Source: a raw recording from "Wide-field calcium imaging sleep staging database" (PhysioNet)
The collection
GCaMP recordings of 12 mice at 16.81 Hz, each 10 s epoch scored by the authors as wake, NREM sleep, REM sleep or artefact. This is one recording of many, and nobody chose it for what it shows, so it may be uneventful.
What is filmed: live widefield calcium imaging of the whole dorsal cortex, front apparently up; single cells are not resolved. The authors scored 0-30 s as REM sleep and 30-60 s as awake; this minute was picked to hold a change of state if there was one. No stimulus is mentioned. Grey level reports the processed GCaMP signal: mid-grey is baseline, white +2.2%, black -2.2%; outside the brain is black. One contrast is used throughout, set for this movie alone. The whole-brain mean appears to have been removed, so shared slow waves are hidden and regions can look opposed. The movie has 504 frames over 60 s (about 0.12 s apart), each the mean of 2, enlarged 4-fold. Scale not recorded; no clock, region labels or simultaneous EEG/EMG are shown.

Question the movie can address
How does the spatial pattern of cortical calcium signal vary over this minute, and does it differ between the epochs scored as REM sleep and as awake?

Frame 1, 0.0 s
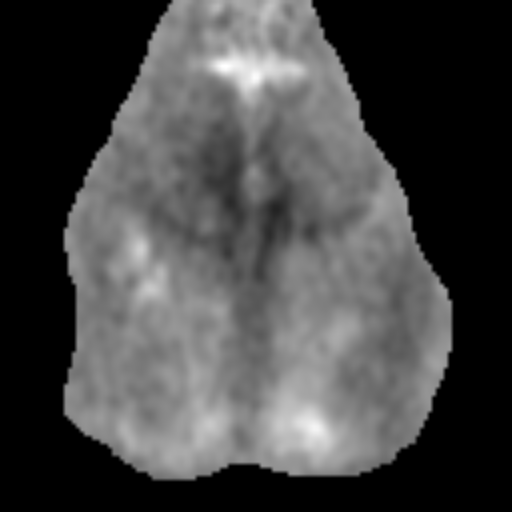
In this mouse we see both cortical hemispheres at once: the front of the brain with the olfactory bulb region at the tip, motor areas beside the midline, somatosensory areas to the sides, and retrosplenial and visual areas toward the back. GCaMP brightens when calcium enters active neurons, so each point pools the activity of many cell bodies and processes. Long-range cortical connections, the thalamus and brainstem and basal forebrain modulators shape which regions are active together. In REM, from other work, high acetylcholine with near-silent noradrenergic and serotonergic neurons keeps the cortex active while the muscles are limp; waking restores those amines, sensory engagement and movement. In other mice motor cortex is suppressed in REM while visual and retrosplenial cortex is more active (PMC9653484). The test is whether the regional pattern shifts across that change.

In this scored REM epoch, activity is uneven but roughly mirrored: medial frontal and motor cortex sits below the brain-wide average on both sides, while posterior, probably visual, cortex is above it, most strongly in one hemisphere. Small patches in lateral, probably somatosensory, cortex are raised mainly on one side. Because the global mean is removed, low means relatively low, not silent. The bright T at the frontal pole follows the large venous sinuses, so it may be vascular rather than neuronal. One frame cannot confirm REM.

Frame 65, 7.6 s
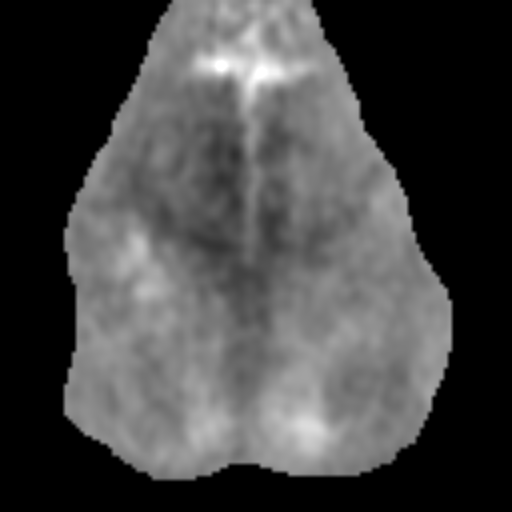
The cortex holds one arrangement through these 7.6 s of scored REM: frontal and motor areas stay below the brain-wide average, and medial posterior, probably visual, cortex stays above it. The contrast wavers within seconds, with the frontal low deepest near 2.5 s and shallower at 3.8 s before returning, so this is fluctuation around a stable pattern rather than a change of state. The low territory ends at a roughly mirrored arc, with a weaker tongue running back along the midline into probable retrosplenial cortex. Callosal links could keep the two sides matched, although a skull suture might sharpen that edge.

The one-sided lateral patches also stay in place. GCaMP transients usually fade within about a second or two, so such persistence needs continued firing, or else a slow blood-related or baseline offset.

The midline streak lengthens and briefly shows a slender side branch at 3.8-5.1 s, strengthening the view that it is a venous sinus with a tributary, not active neurons.

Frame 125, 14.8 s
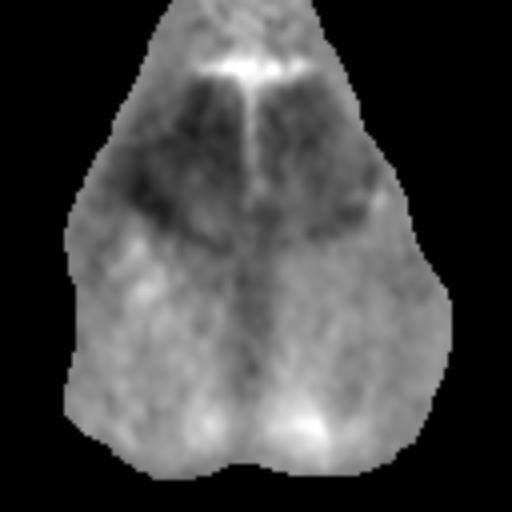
The front-back contrast strengthens in this scored REM epoch, and the frontal low changes shape. At 7.6 s it was deepest beside the midline. From about 10-11 s a deeper focus forms at its lateral rear edge in one hemisphere, probably lateral motor or forelimb somatosensory cortex, and persists. By 14.8 s both frontal territories are lower, unequally, while medial posterior cortex is higher on both sides.

Other imaging work reports strong retrosplenial and visual activity in REM. The bright posterior cortex fits that, but the midline strip, probably retrosplenial, stays relatively low. Less thalamocortical drive to frontal cortex is one guess, but mean removal means a posterior rise alone could push the front down. The slow build also allows a blood-volume contribution. The frontal sinus signal rises and falls as the lateral low persists, so the two probably have different sources.

The lateral patches are not strictly one-sided: a smaller raised spot borders the opposite frontal low.

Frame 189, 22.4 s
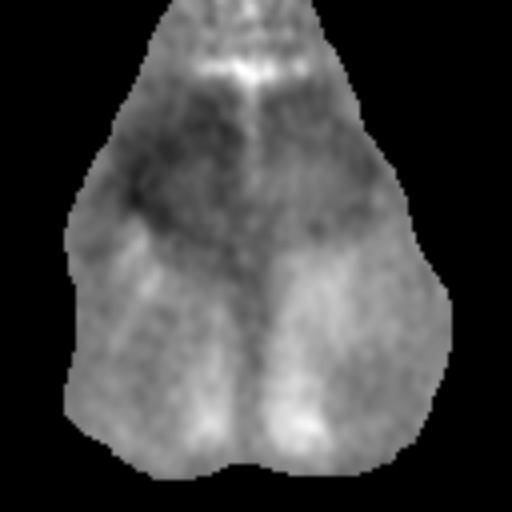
Posterior medial cortex recruits a longer territory while this scored REM pattern otherwise holds. The raised activity was concentrated near the back at 14.8 s. By 17-18 s it runs forward beside the midline on both sides, and in one hemisphere it already reaches probable parietal cortex by 17.4-18.7 s and still does at 22.4 s. These bands probably span medial visual, parietal and lateral retrosplenial areas, whose mutual connections could activate them together. That would fit the REM retrosplenial activity reported elsewhere (PMC9653484). I earlier called the low midline strip retrosplenial, but it is narrow enough that overlying sagittal sinus could account for part of it.

The frontal hemispheres diverge: the one with the lateral low stays well below average, while its partner is nearer baseline at 22.4 s. Shared callosal input evidently does not enforce equality, though unequal blood volume could also contribute.

The frontal low becomes briefly shallower near 17 s as the sinus signal weakens, but the two then part: by 17.9 s the frontal low is back to full depth while the sinus is at its weakest, and the sinus regains its strength only near 20 s. Cortex and vessel therefore follow different time courses here, so one shared vascular influence is an unlikely explanation for the frontal low.

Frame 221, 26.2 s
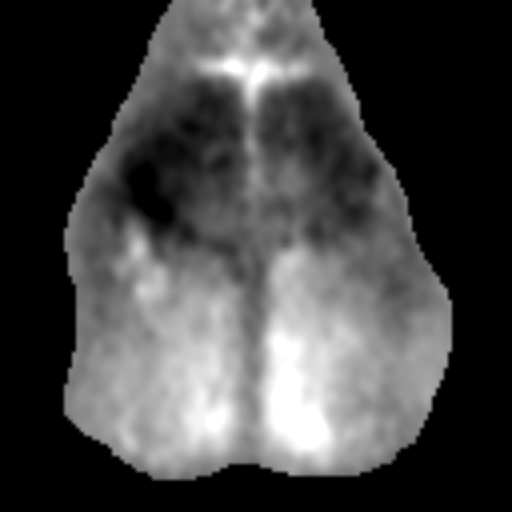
Posterior cortex surges late in this scored REM epoch. From 22.4 to 25.6 s the front-back pattern only wavers, then between 25.8 and 26.2 s both medial posterior bands rise steeply, by roughly 0.6-0.9% in about 0.4 s. One reaches the top of the display range, while the other hemisphere's rise spreads sideways across probable visual cortex. The frontal territories drop at the same moment.

A rise this fast suits a burst of synchronized firing reported by GCaMP better than blood volume, which usually builds over a second or more. Probably linked visual, parietal and retrosplenial areas were recruited together. In other mice such occipital activation in REM comes as transient events, stronger in phasic REM and following pontine waves (PMC9653484), though eye movements and EEG are not visible here. The frontal drop is broad: medial frontal cortex falls at least as much as the lateral focus, which was already lowest and now reaches the bottom of the display range. Mean removal alone could therefore produce much of it, and an added local decrease cannot be shown.

The frontal divergence at 22.4 s was partly transient: the partner hemisphere is now well below average too, with its own lateral low. One surge does not establish awakening; the pattern is stronger, not rearranged.

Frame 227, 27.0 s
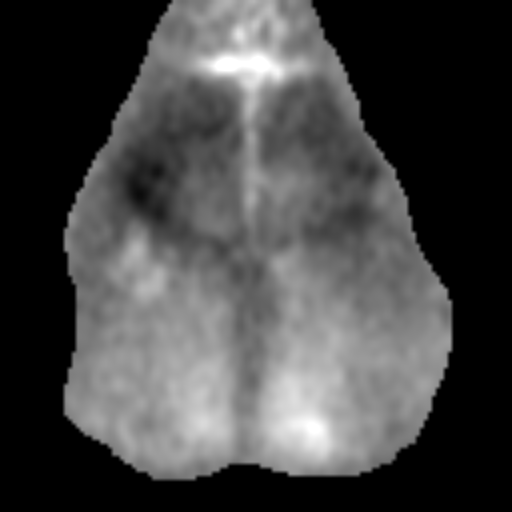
The posterior surge ends as a burst of about a second, and its parts switch off in sequence. Medial posterior cortex stays strongly raised until about 26.6 s. Its forward portion, probably parietal and lateral retrosplenial cortex, fades first at 26.7 s while probable visual cortex at the back remains high. By 27.0 s only a small caudal focus in one hemisphere is still bright. Firing probably stopped earlier in the forward areas, with visual cortex driven slightly longer, although a larger starting signal there would also outlast the rest.

A fall within roughly 0.4 s fits calcium clearing after a synchronized burst and further weakens a blood-volume explanation. Both frontal territories rebound together with the posterior fall, as mean removal alone could produce, yet the lateral focus remains lowest, so a persistent local difference survives.

The frontal sinus signal stays strong throughout, separating it from these fast cortical changes. The front-back pattern weakens but is not replaced, so awakening is not evident.

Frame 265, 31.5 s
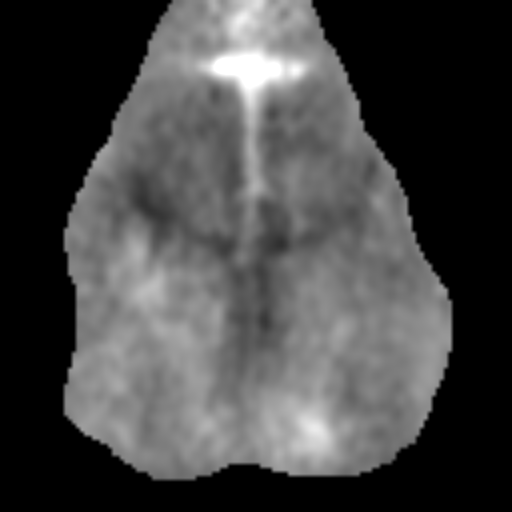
Posterior medial cortex rises again at 27.4-27.7 s, about half as high as the first surge, so the low at 27.0 s was a trough between two bouts. The forward parts fade by about 28.1 s, while activity spreads sideways into lateral posterior, probably visual, cortex on both sides until about 29 s. The caudal foci in probable visual cortex stay strong longest, to about 30 s on one side and 31.2 s on the other. This repeats the earlier fading order, now over seconds, and suggests local drive there outlasts the wider recruitment. Meanwhile the frontal low forms a mirrored arc, with a deep lateral focus on each side around a lighter medial motor core.

Across the scored REM-to-wake boundary, the front-back contrast then weakens. Frontal cortex moves toward the brain-wide average from about 30.2 s, unevenly between hemispheres, and the caudal foci drop sharply between 31.2 and 31.4 s. The pattern is flatter but not replaced: the lateral focus is still the deepest low, now joined by the rear midline and the frontal border. Arousal could be ending the REM pattern as noradrenergic input returns, but mean removal would hide a global rise. The narrow midline lines might instead reflect vessels or slight movement, and another trough remains possible.

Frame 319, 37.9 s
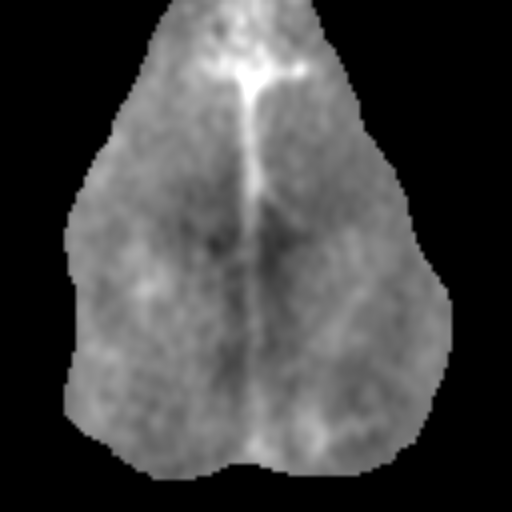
Cortical activity rearranges about seven seconds into scored wake; until then it loses the REM-like pattern in steps. The pattern briefly strengthens at 32.7-33.0 s, then the long-lived lateral frontal low fades into its surroundings by about 34 s. Frontal cortex stays moderately low through 35.8 s, posterior cortex is mildly raised, and a caudal, probably visual, focus in one hemisphere stays clearly raised, without a return of the strong surges. At about 36.2-37.1 s probable somatosensory-parietal cortex rises in one hemisphere. Frontal cortex jumps upward near 37.1 s, and by 37.9 s its anterior and lateral parts are close to the brain-wide average, while the low is confined to posterior medial motor and probable retrosplenial cortex on both sides.

Frontal and somatosensory recruitment with facial movement, and retrosplenial activity that is lower than in REM, are reported in waking mice (PMC9653484), so this would fit waking, but no behaviour is visible. The opposite frontolateral margin flares at 36.3 s as a thin rim, which suits a small shift of the head or brain better than firing. The sinus and its tributaries brighten near 34 s, dip near 35 s, and brighten again at 35.7-36.4 s along most of the midline, so blood-related changes or movement probably contribute too.

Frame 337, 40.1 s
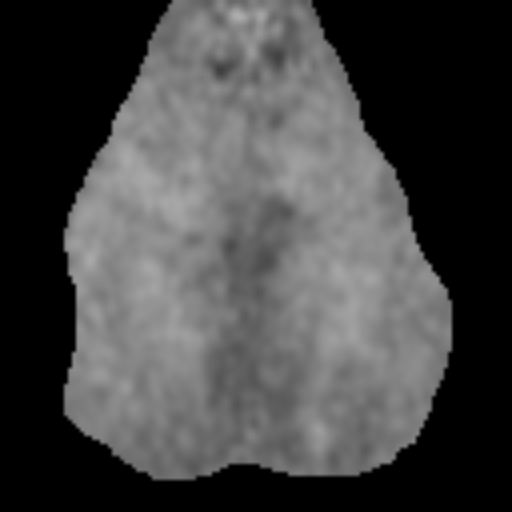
Awake-scored cortex settles into a flatter pattern, with a relative low along the posterior midline and lateral and frontal areas near or slightly above the brain-wide average. The low was deepest in posterior medial motor cortex until about 39.7 s. By 40.1 s it is shallower there but spreads back through medial posterior cortex on both sides, much wider than a sinus, so retrosplenial cortex is probably truly part of it. The former REM arrangement is now partly reversed, which would fit sensory and motor areas being engaged while retrosplenial drive falls, although mean removal hides absolute levels.

The sinus signal declines steadily through these two seconds, roughly together along its length, and by 40.1 s its frontal end is slightly below baseline. That suits a shift in venous blood volume or oxygenation better than neural firing. In other mice blood volume is high in REM, and cortical arterioles constrict within a few seconds of waking from it (PMC7758068), so the timing would fit arousal. The midline low outlasts most of this fading, so the two are not simply coupled. The lateral somatosensory patches stay mildly raised but lose their contrast as nearby cortex rises, while the caudal, probably visual, focus falls to the average.

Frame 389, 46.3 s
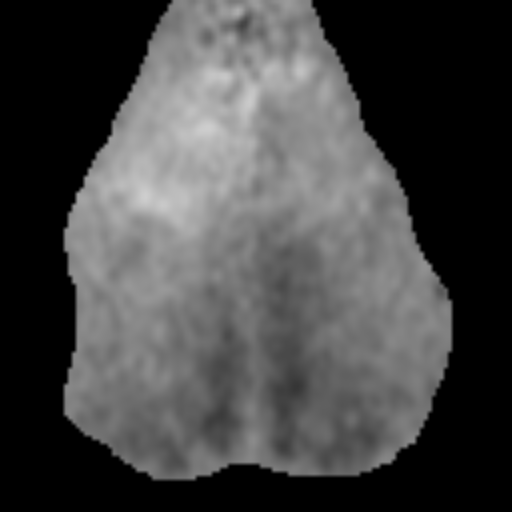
The awake-scored cortex now reverses the REM arrangement outright. Frontal and motor areas rise above the brain-wide average, while medial posterior cortex falls well below it. The pattern arrives in bouts: one hemisphere's frontal-motor territory rises by 43.0 s, weakens by 44.3 s, then is raised again by 46.3 s, with a raised lateral rear border, probably lateral motor or forelimb somatosensory cortex. The partner hemisphere rises less, with a divide near the midline. Such one-sided bouts would fit asymmetric movement or whisking, but no behaviour is visible.

By 46.3 s two low bands flank a lighter midline, so the low lies in cortex itself, probably retrosplenial and medial visual, rather than just the sinus. Mean removal could exaggerate this opposition.

The frontal sinus region is mostly below baseline from 40 to 44.5 s and dips deepest at 43.7 s, less than a second after the frontal peak. Sinus and tributary then swing bright within about 1.5 s, peak near 45.4 s and largely fade by 46.3 s. A blood response trailing the frontal bout could produce the dip, since blood absorbs the light, but the quick upswing leaves room for movement.

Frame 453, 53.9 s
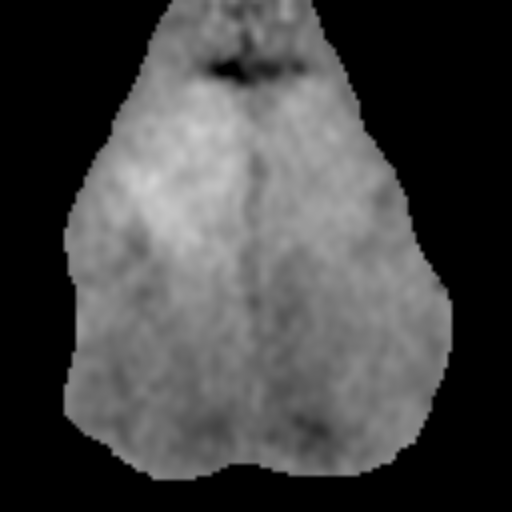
The awake cortex holds its reversed arrangement for nearly eight seconds, so this looks like a sustained state with rhythmic fluctuations. Frontal-motor cortex stays above the brain-wide average, more in one hemisphere, and crests about every three seconds, near 47.1, 50.2 and 53.7 s. A lateral rear focus in probable lateral motor or forelimb somatosensory cortex is strongest at 47.1 s. The opposite hemisphere crests at the same moments but more weakly, suggesting callosal or shared thalamic drive; paired limb or whisker movement is possible but unseen. Medial posterior cortex stays relatively low, but its two bands soften, leaving the deepest low in caudal, probably visual, cortex by 53.9 s.

The venous sinuses swing strongly negative near 48.0 and 51.2 s, each about a second after a frontal crest, recover partly to fully between, and are falling again by 53.9 s. A delayed darkening is what a blood response to cortical activity would give, because widened vessels absorb more light (PMC12119086). Movement could still contribute. Vessels with little GCaMP may also carry an inverted imprint of the removed mean, but an imprint of the frontal activity itself would not be delayed.

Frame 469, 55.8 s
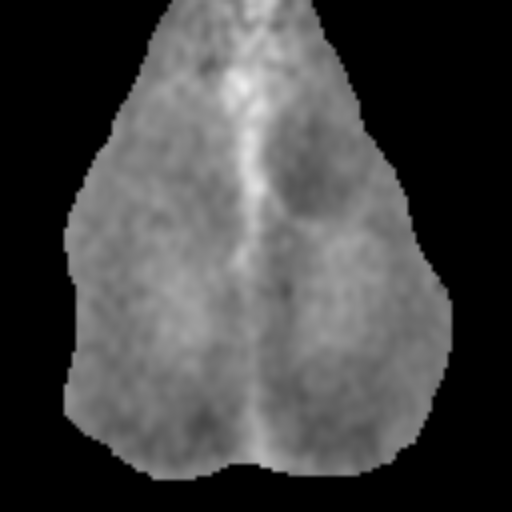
The awake cortex loses its frontal-motor dominance, showing that a sustained arrangement is only one pattern within scored wake. The more active frontal hemisphere peaks once more near 54.1 s and then fades toward the brain-wide average by 55.5 s, as expected if firing in motor and forelimb areas winds down. By 55.8 s the opposite frontal-motor territory is clearly low, while mirrored patches of probable somatosensory-parietal cortex rise, perhaps through callosal or shared thalamic drive. Caudal, probably visual, cortex remains low, so this is not a return to the REM pattern.

An abrupt event opens this change. Within about 0.4 s from 54.2 s one frontolateral margin flickers, both parietal territories flash up for a single frame at 54.3 s, and the opposite frontal low with midline brightening appears at 54.4-54.5 s and largely reverts by 54.7 s. This is the sharpest frame-to-frame change of the minute so far. The second frontal low, at 55.8 s, also takes only about 0.3 s, with the sinus bright along its length and a sharp vessel-like border. Such speed makes movement a strong alternative to firing. At 54.5 s the midline brightens while the frontal sinus stays negative, so an inverted imprint of the removed mean cannot alone explain the vessels.

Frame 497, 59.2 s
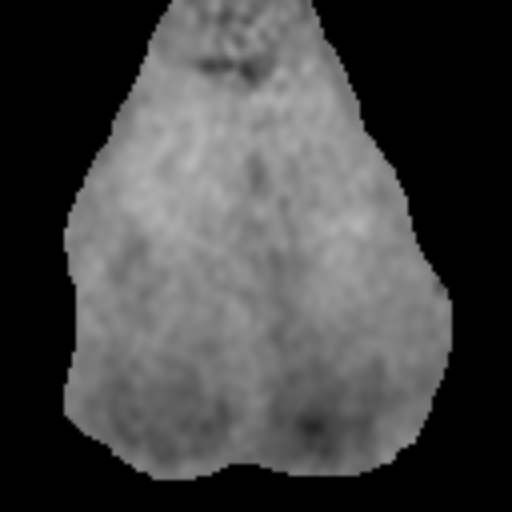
Awake-scored cortex returns to its front-high, back-low arrangement, so the loss of frontal dominance at 55.8 s was an interruption. The frontal low and mirrored parietal patches largely fade by 56.4 s, leaving a weak medial motor low in one hemisphere until about 58.1 s. Probable forelimb somatosensory cortex is raised from about 56.2 s in the hemisphere favoured earlier and joined by the opposite side from about 57.6 s. By 59.2 s frontal-motor cortex is mildly raised on both sides, still more in the favoured hemisphere. Callosal or shared thalamic drive could link the sides. Caudal, probably visual, cortex stays low throughout, deepest in one hemisphere.

The sinus shrinks from its full length to a bright frontal stretch and a lighter posterior midline by 56.9 s. Its frontal end then fades to baseline by about 58 s, flickers, and settles below it by 59.2 s while cortex changes little there, favouring a vascular or movement source.

Across the minute, scored REM favoured posterior medial cortex and later wake mostly favoured frontal-motor cortex, with a lag of several seconds. One transition, with the mean removed, cannot show that state alone caused this.

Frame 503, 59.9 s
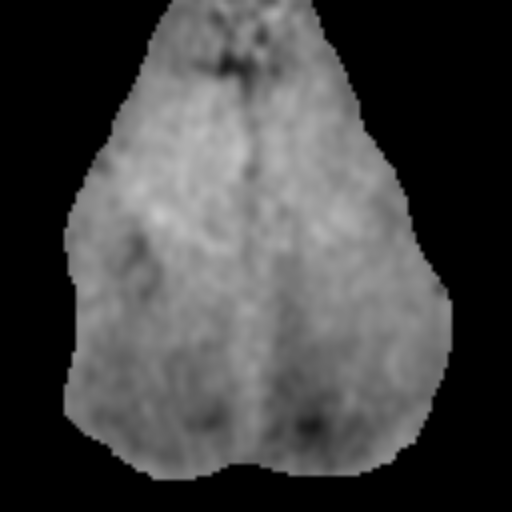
The awake cortex ends the minute in the same front-high, back-low arrangement, with no change of state. Frontal-motor activity again favours one hemisphere, the side favoured at 46-54 s: it rises a little further at 59.3 s, then eases and is modestly raised again at 59.9 s. The recurrence of this bias suggests uneven motor or forelimb drive, although its flicker is close to noise and no movement can be seen.

Just behind that hemisphere's raised border, a small low in probable somatosensory cortex persists and is clearest at 59.9 s, perhaps from local inhibition or a vessel. It lies where the lateral patches stood out in scored REM, so that site has reversed sign. Caudal, probably visual, cortex keeps its deep one-sided focus throughout, so it is not part of the frontal fluctuation.

The frontal sinus stays negative and a faint low extends back along the anterior midline, while the posterior midline stays lighter than the cortex beside it. The midline therefore does not act as one uniform vascular signal.

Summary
Cortical regions fire together through callosal, thalamic and neuromodulatory links, and GCaMP reports their pooled activity here relative to the brain-wide mean. In scored REM, frontal-motor cortex stayed relatively low and medial posterior cortex, probably visual with lateral retrosplenial, relatively high, as reported for REM in other mice (PMC9653484). From about 10 s one hemisphere developed a lasting lateral frontal low, and by 17-19 s the posterior bands reached toward probable parietal cortex. Posterior cortex surged at 25.8-26.6 s, dipped at 27.0 s and rose again, about half as high, at 27.4-27.7 s; forward areas faded by 28.1 s, before the caudal foci. The contrast weakened at 30.2-31.5 s but persisted until about 35.8 s, though the lateral low was gone by 34 s. By 37.9 s the low was confined to posterior medial motor and retrosplenial cortex. From about 43 s frontal-motor cortex was mostly high and posterior cortex low, cresting about every three seconds, interrupted at 54.3-56.4 s and resumed by 59.2 s. Restored aminergic tone and motor engagement could explain this reversal, but neither was measured.

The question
The movie answers partly. The spatial pattern clearly varies and differs between most of the two scored epochs: frontal low with posterior high at 0.0 and 22.4 s, against frontal high with posterior low at 53.9 and 59.9 s. The change does not coincide with the 30 s boundary. A weakened REM-like pattern lasts to about 35.8 s, 37.9 s is intermediate, and 55.8 s shows that wake has more than one pattern. Scoring in 10 s epochs cannot place the awakening exactly. A second REM-to-wake recording of this mouse repeats the sequence: its REM map matches this one closely, its first 10 s of wake still resemble REM, and the next 10 s are reversed. The pattern is not a signature of REM, however. NREM epochs in that recording look like the later wake here, NREM before REM in a third recording looks like REM here, and one other mouse's REM-to-wake recording shows no such reversal. With the mean removed and no EEG, EMG or behaviour shown, state cannot be separated from movement, blood signals or slow drift, nor absolute activity determined.

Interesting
1. Fixed sites reverse sign. The caudal foci and one hemisphere's lateral patches are raised in REM (0.0, 22.4 s) and low, the patches only slightly, at 53.9 and 59.9 s. These may be state-sensitive local circuits, or sites where GCaMP expression or optics exaggerate a shared signal. The reversal is clear, its cause uncertain; the likeness of some NREM epochs to either pattern favours a slow signal that does not strictly follow state. Compare many transitions with the mean restored, and map expression and sensory areas.

2. Posterior surges end in order, forward areas before caudal visual cortex: by only 0.1-0.2 s at 26.5-26.8 s, and by two to three seconds after 28.1 s. This could be phasic REM activity with longer local visual drive. A larger starting signal could mimic it, and one caudal focus is cut off at the top of the display range. I am moderately sure of the order, unsure of its cause. Normalise decay times across many surges and record EEG and eye movements.

3. The frontal sinus is bright in REM and often negative in later wake, and in wake it falls about 0.6 s after each frontal-motor rise. That delay suits a blood response to cortical activity, and blood volume is known to be high in REM and arterioles to constrict within seconds of waking from it (PMC7758068). Movement and mean removal may still contribute. The reversal and delay are clear, their source is not. Test with haemoglobin imaging, a GFP control and motion tracking.

